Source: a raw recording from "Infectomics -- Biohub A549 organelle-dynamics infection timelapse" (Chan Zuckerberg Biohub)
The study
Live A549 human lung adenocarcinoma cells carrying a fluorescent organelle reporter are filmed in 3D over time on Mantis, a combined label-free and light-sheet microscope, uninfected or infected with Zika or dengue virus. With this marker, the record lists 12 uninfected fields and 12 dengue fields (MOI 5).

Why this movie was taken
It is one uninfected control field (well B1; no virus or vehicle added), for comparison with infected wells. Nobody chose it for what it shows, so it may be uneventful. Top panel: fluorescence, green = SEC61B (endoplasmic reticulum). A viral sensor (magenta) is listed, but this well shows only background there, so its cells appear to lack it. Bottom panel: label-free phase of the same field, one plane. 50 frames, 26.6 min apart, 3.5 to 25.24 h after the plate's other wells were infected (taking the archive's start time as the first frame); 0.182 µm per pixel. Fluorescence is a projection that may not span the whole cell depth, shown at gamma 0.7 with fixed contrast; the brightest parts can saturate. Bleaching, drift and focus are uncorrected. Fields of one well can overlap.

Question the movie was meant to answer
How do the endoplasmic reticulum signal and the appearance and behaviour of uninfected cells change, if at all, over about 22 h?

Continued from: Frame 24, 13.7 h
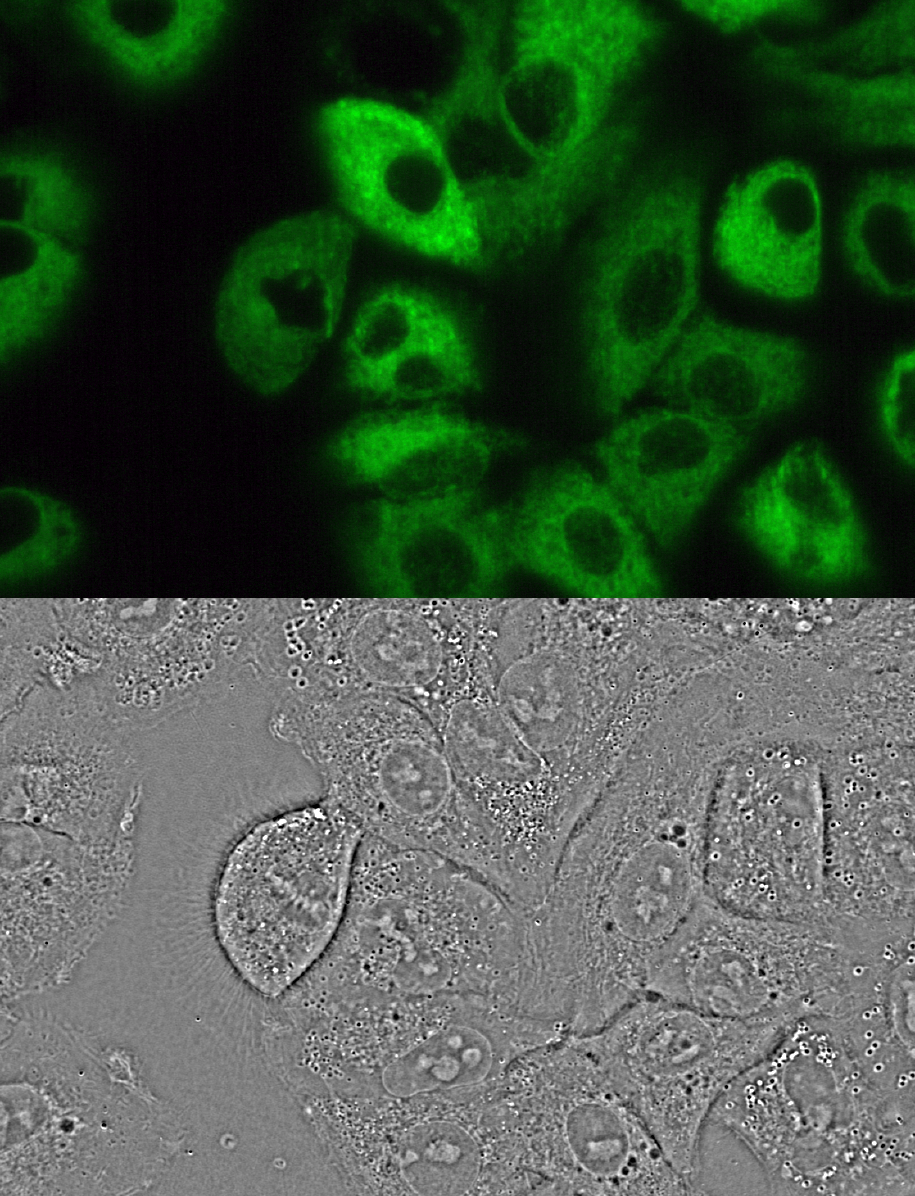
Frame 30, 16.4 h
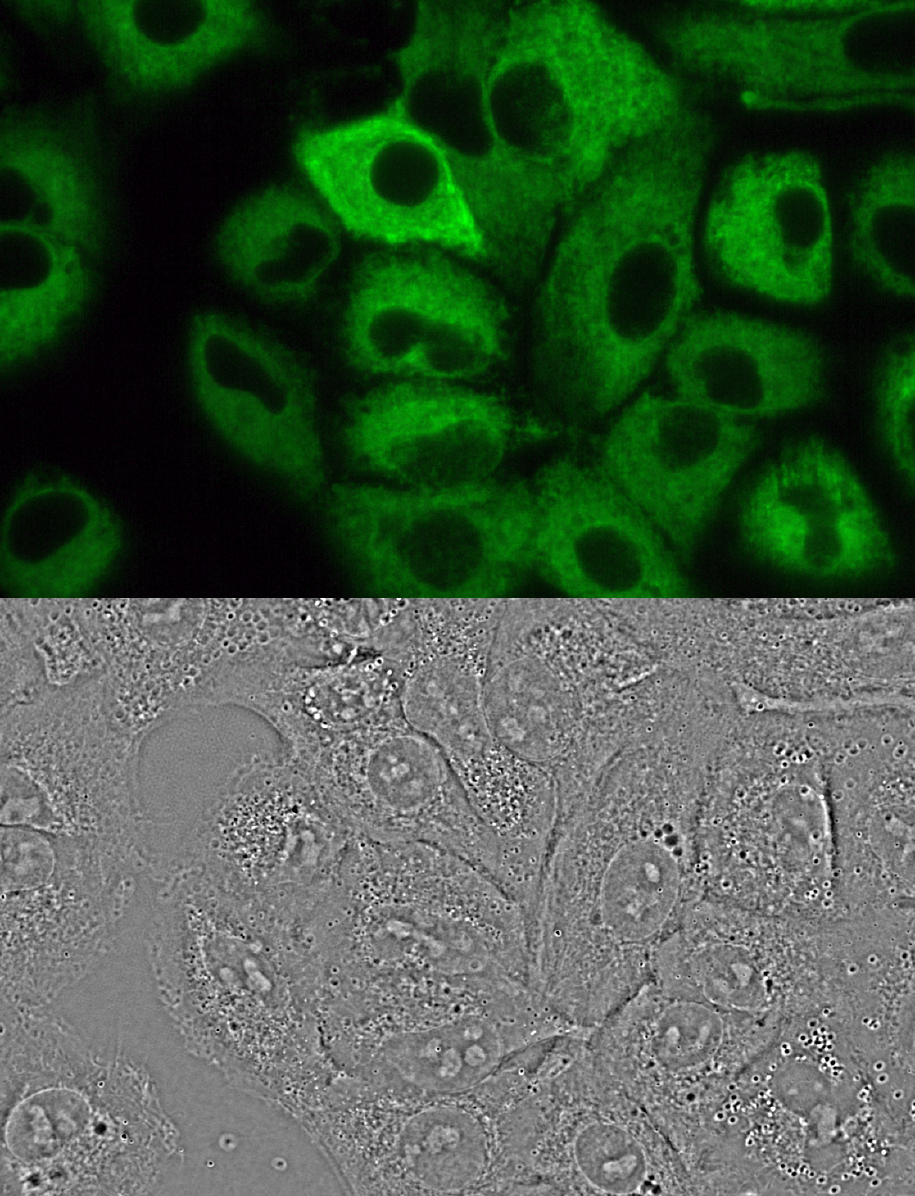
The granule-rich cell completes the third clear division. By 14.1 h two lobes meet at a very narrow neck, so anaphase and most furrow ingression, probably driven by an actomyosin ring, fell between frames. By 14.6 h both daughters are flattening and SEC61B outlines their nuclear areas, fitting envelope reassembly from ER. Slower spreading follows: nuclei enlarge but stay indented, nucleoli become clear, and one daughter extends well into the open space. Their lamellae now approach the cells across the gap, leaving a rounded pocket of bare substrate.

The broad cell's remaining bilobed daughter shows its two nuclear compartments broadly joined by 16.4 h, favouring one deeply folded nucleus over separate pieces.

A nearly reporter-dark cell beside the brightest cell also very probably divides. It rounds up by 15.0 h, and by 15.9 h two compact cells lie in its place, one at the field's edge. Faint SEC61B puncta now border two dark nuclear areas where one large nucleus lay at 14.6 h; the furrow itself fell between frames.

The long-compact cell finally loosens, one thick border softening and its nucleus emerging in phase, consistent with delayed spreading rather than death.

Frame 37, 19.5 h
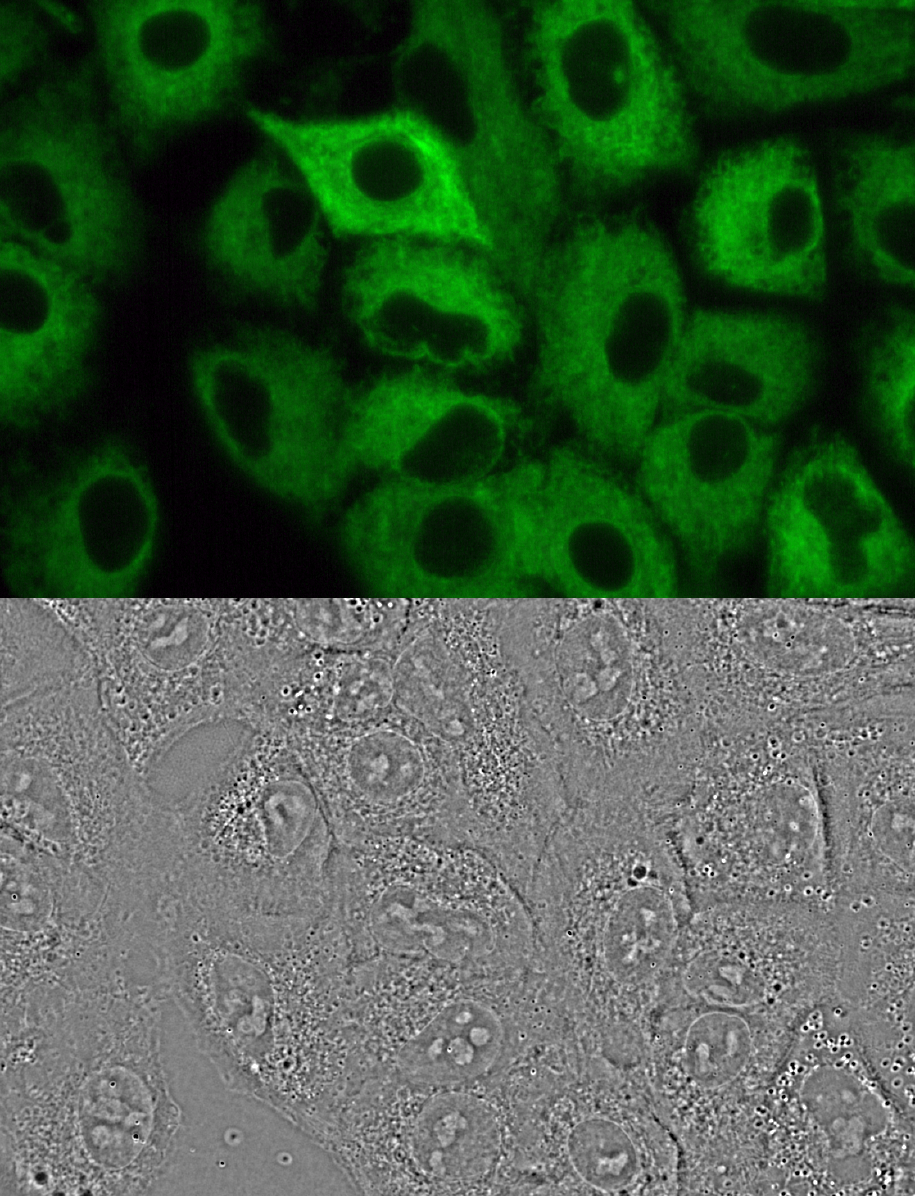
The cells are closing gaps and flattening, with no division or death visible. Lamellae from the granule-rich daughters and the cells opposite meet across the channel beside the bare pocket, which shrinks from about 420 µm² at 16.4 h to about 110 µm² by 19.0 h; protrusion, probably actin-driven, outpaces retraction there. The brightest cell draws out a pointed end toward the pocket. A lone cell that has crept in from the field's edge, not the isolated cell followed earlier, keeps a broad lamella ahead of it as its nucleus advances about 12 µm toward open substrate.

Retraction continues elsewhere: the large spindle-shaped cell beside the broad cell's daughters loses its tapered ends. Brief SEC61B-channel puncta along its border at 17.3–18.6 h may be ER in its withdrawing edge.

The broad cell's bilobed daughter now has one continuous, scalloped nuclear outline, and phase shows nucleoli throughout, further supporting a folded nucleus over separate pieces. The granule-rich daughters' nuclei lose some indentation, perhaps as growth and flattening smooth the envelope.

The compact, nearly reporter-dark cell flattens, revealing nucleoli; this fits post-mitotic spreading and argues against death.

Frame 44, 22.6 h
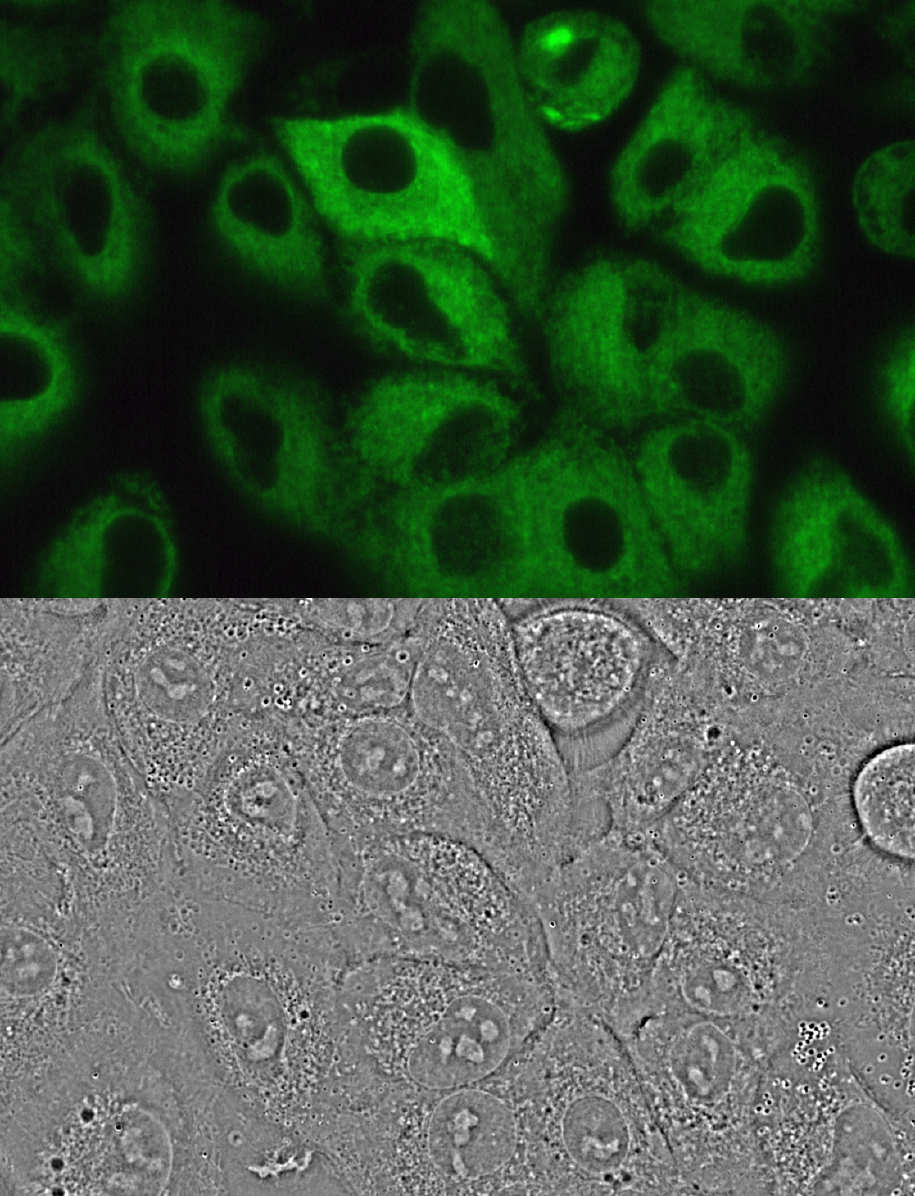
The culture is still proliferating as it fills in: two more cells divide and two others round up. At the field's edge, a spread, wide cell thickens by 19.9 h, shows two lobes in phase by 20.4 h and has become two flattening cells with small nuclei by 20.8 h.

The large spindle-shaped cell follows. By 20.4 h it contracts amid retraction fibres, and SEC61B encloses a shrunken, irregular clear area, fitting envelope breakdown. By 20.8 h two small, rounded daughters touch at a narrow contact, each with small clear areas in its ER, so chromosome separation and most furrowing fell within that interval of about 27 min. They flatten and spread apart, pressing against different neighbours as their nuclei enlarge. The earlier loss of its tapered ends may thus have partly been pre-mitotic retraction.

A neighbouring cell with an indented, SEC61B-rimmed nucleus loses its large nucleoli in phase by 22.1 h, as expected in prophase. By 22.6 h it has rounded, with SEC61B concentrated in patches beside a clear zone, probably ER displaced around chromosomes. Another rounded cell at the edge is probably mitotic too, though detachment is possible.

Neighbouring lamellae close the bare pocket between 21.2 h, when a sliver remains, and 21.7 h. The bilobed daughter's nucleus remains folded, without visible harm.

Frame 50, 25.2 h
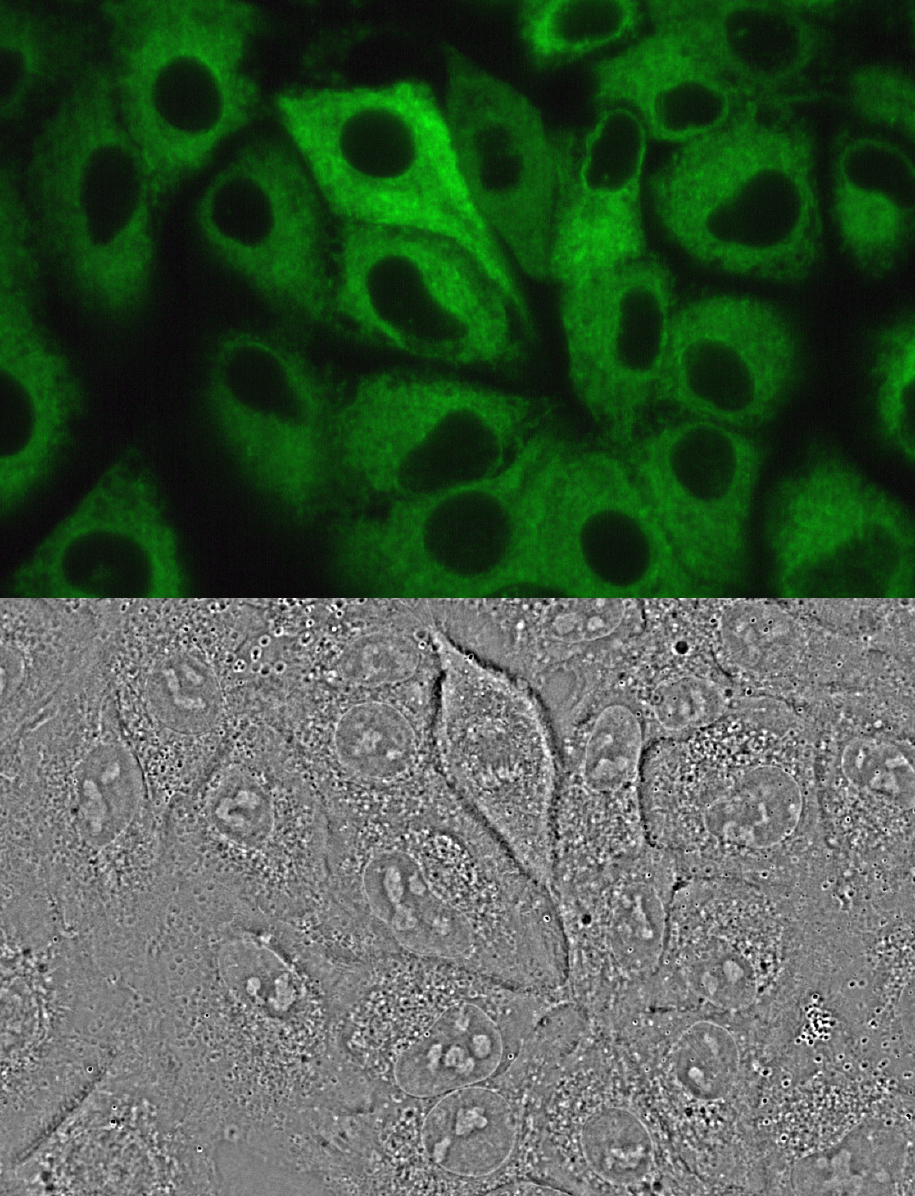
Mitosis continues to the end of the movie. The rounded cell with patchy SEC61B divides by 23.0 h into two thick cells, each soon with an ER-bounded nucleus. One daughter then elongates into the gap beside its neighbours, its ER massed ahead of the nucleus on the side facing the gap, while both nuclei enlarge. The rounded edge cell flattens by 23.5 h with a nucleus and later clear nucleoli, which argues against detachment and fits mitotic exit, though no sister is seen.

The dim, long cell beside the brightest cell now enters mitosis. Its lobed nuclear area is clear at 24.4 h. By 24.8 h SEC61B-marked membrane cuts radially into it between dark clumps and phase shows a striped mass there, probably condensed chromosomes, fitting envelope breakdown and prometaphase; the cell is still spread. By 25.2 h the cell has contracted into a thick-edged spindle with a central band in phase, probably chromosomes near metaphase.

Over about 22 h, SEC61B shifts mainly with mitosis, cell shape and optical section. Interphase cells retain perinuclear ER without lasting rearrangement, and no clear death is seen.

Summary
These A549 cells form a proliferating monolayer that closes gaps by crawling and spreading, while the SEC61B-marked ER follows changes in cell shape and nuclear state. From 3.5 to 7.0 h, cells mainly exchange protrusion for contact tension, probably through actin assembly and actomyosin pulling. Six divisions are then evident: around 8.4, 9.3, 14.1, 20.4, 20.8 and 23.0 h. A nearly reporter-dark cell very probably divides at 15.0–15.9 h, and two cells at the field's edge round up (9.3 and 22.6 h) and flatten again without a visible sister. One more cell appears to be in mitosis at 25.2 h, with a central band, probably chromosomes.

In each well-resolved division, the cell contracts and SEC61B surrounds or invades a ragged clear zone, fitting nuclear envelope breakdown and merging of its membrane with the ER. The daughters flatten within about an hour, SEC61B again outlines their nuclei, and the nuclei then enlarge over hours as nucleoli become clear. Spreading daughters and neighbours take the open substrate from roughly a fifth of the field to under 1%; the rounded bare pocket of 16.4 h is gone by 21.7 h. No clear death is seen.

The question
This movie answers the question partly. Interphase cells keep a perinuclear ER that thins outward, from 3.5 to 25.2 h, without lasting rearrangement or aggregates. Larger changes are transient and mitotic (7.9, 8.8, 13.7, 20.4, 22.6 and 24.8 h). The monolayer becomes denser and more continuous, with clearer nucleoli (compare 3.5, 16.4 and 25.2 h).

SEC61B also dims across the field: the median signal over cells falls by roughly 40%, almost all of it by about 14 h, and then levels off. Another field of the same well dims by about a third. The brightest cell, largely saturated at 3.5 h and not at all by about 12 h, never divides in view, so dilution by division cannot explain its loss. Bleaching, focus, cell thickness or lower reporter expression could, so ER amount cannot be judged. Fine peripheral ER comes and goes with the optical section. One control field cannot show typical variability or any infection effect.

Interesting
1. Folded nuclei appear reversible and compatible with division. The granule-rich cell divides despite a lobed nucleus, and its daughters' indented nuclei at 16.4 h look smoother by 25.2 h. The broad cell's daughters each show two nuclear compartments at 11.5 h; one soon has a smooth oval nucleus, the other a single folded one. Spreading might unfold the envelope, as it does in other epithelial cells allowed to respread (PMC13650492). Some folds just before mitosis may instead belong to late G2 or prophase (PMC10338514). Confidence is moderate; 3D imaging of lamin and DNA, with actomyosin or microtubule inhibition, would test this.

2. Crowding may limit mitotic rounding, as it can under imposed confinement (PMC4696517). The cell at 25.2 h stays a pointed spindle between neighbours while bearing a probable chromosome band. Against this, the granule-rich cell was also pointed at 13.7 h with open substrate beside it, and a crowded cell rounded fully at 22.6 h. The last cell, still spread at 24.8 h, could simply be early in rounding, so confidence is low. Filming every few minutes at several densities, with DNA and cortical actin markers, would distinguish these.

3. Coarse refractile granules, obvious in several cells at 3.5 h, largely give way to finer granularity by about 20 h, though one cell keeps a dense cluster to 25.2 h. Lipid use, vesicle turnover or dilution by division could contribute, but focus could too, and another field of the same well begins with few such granules. Confidence is low; lipid-droplet and lysosome dyes with full phase stacks would test it.

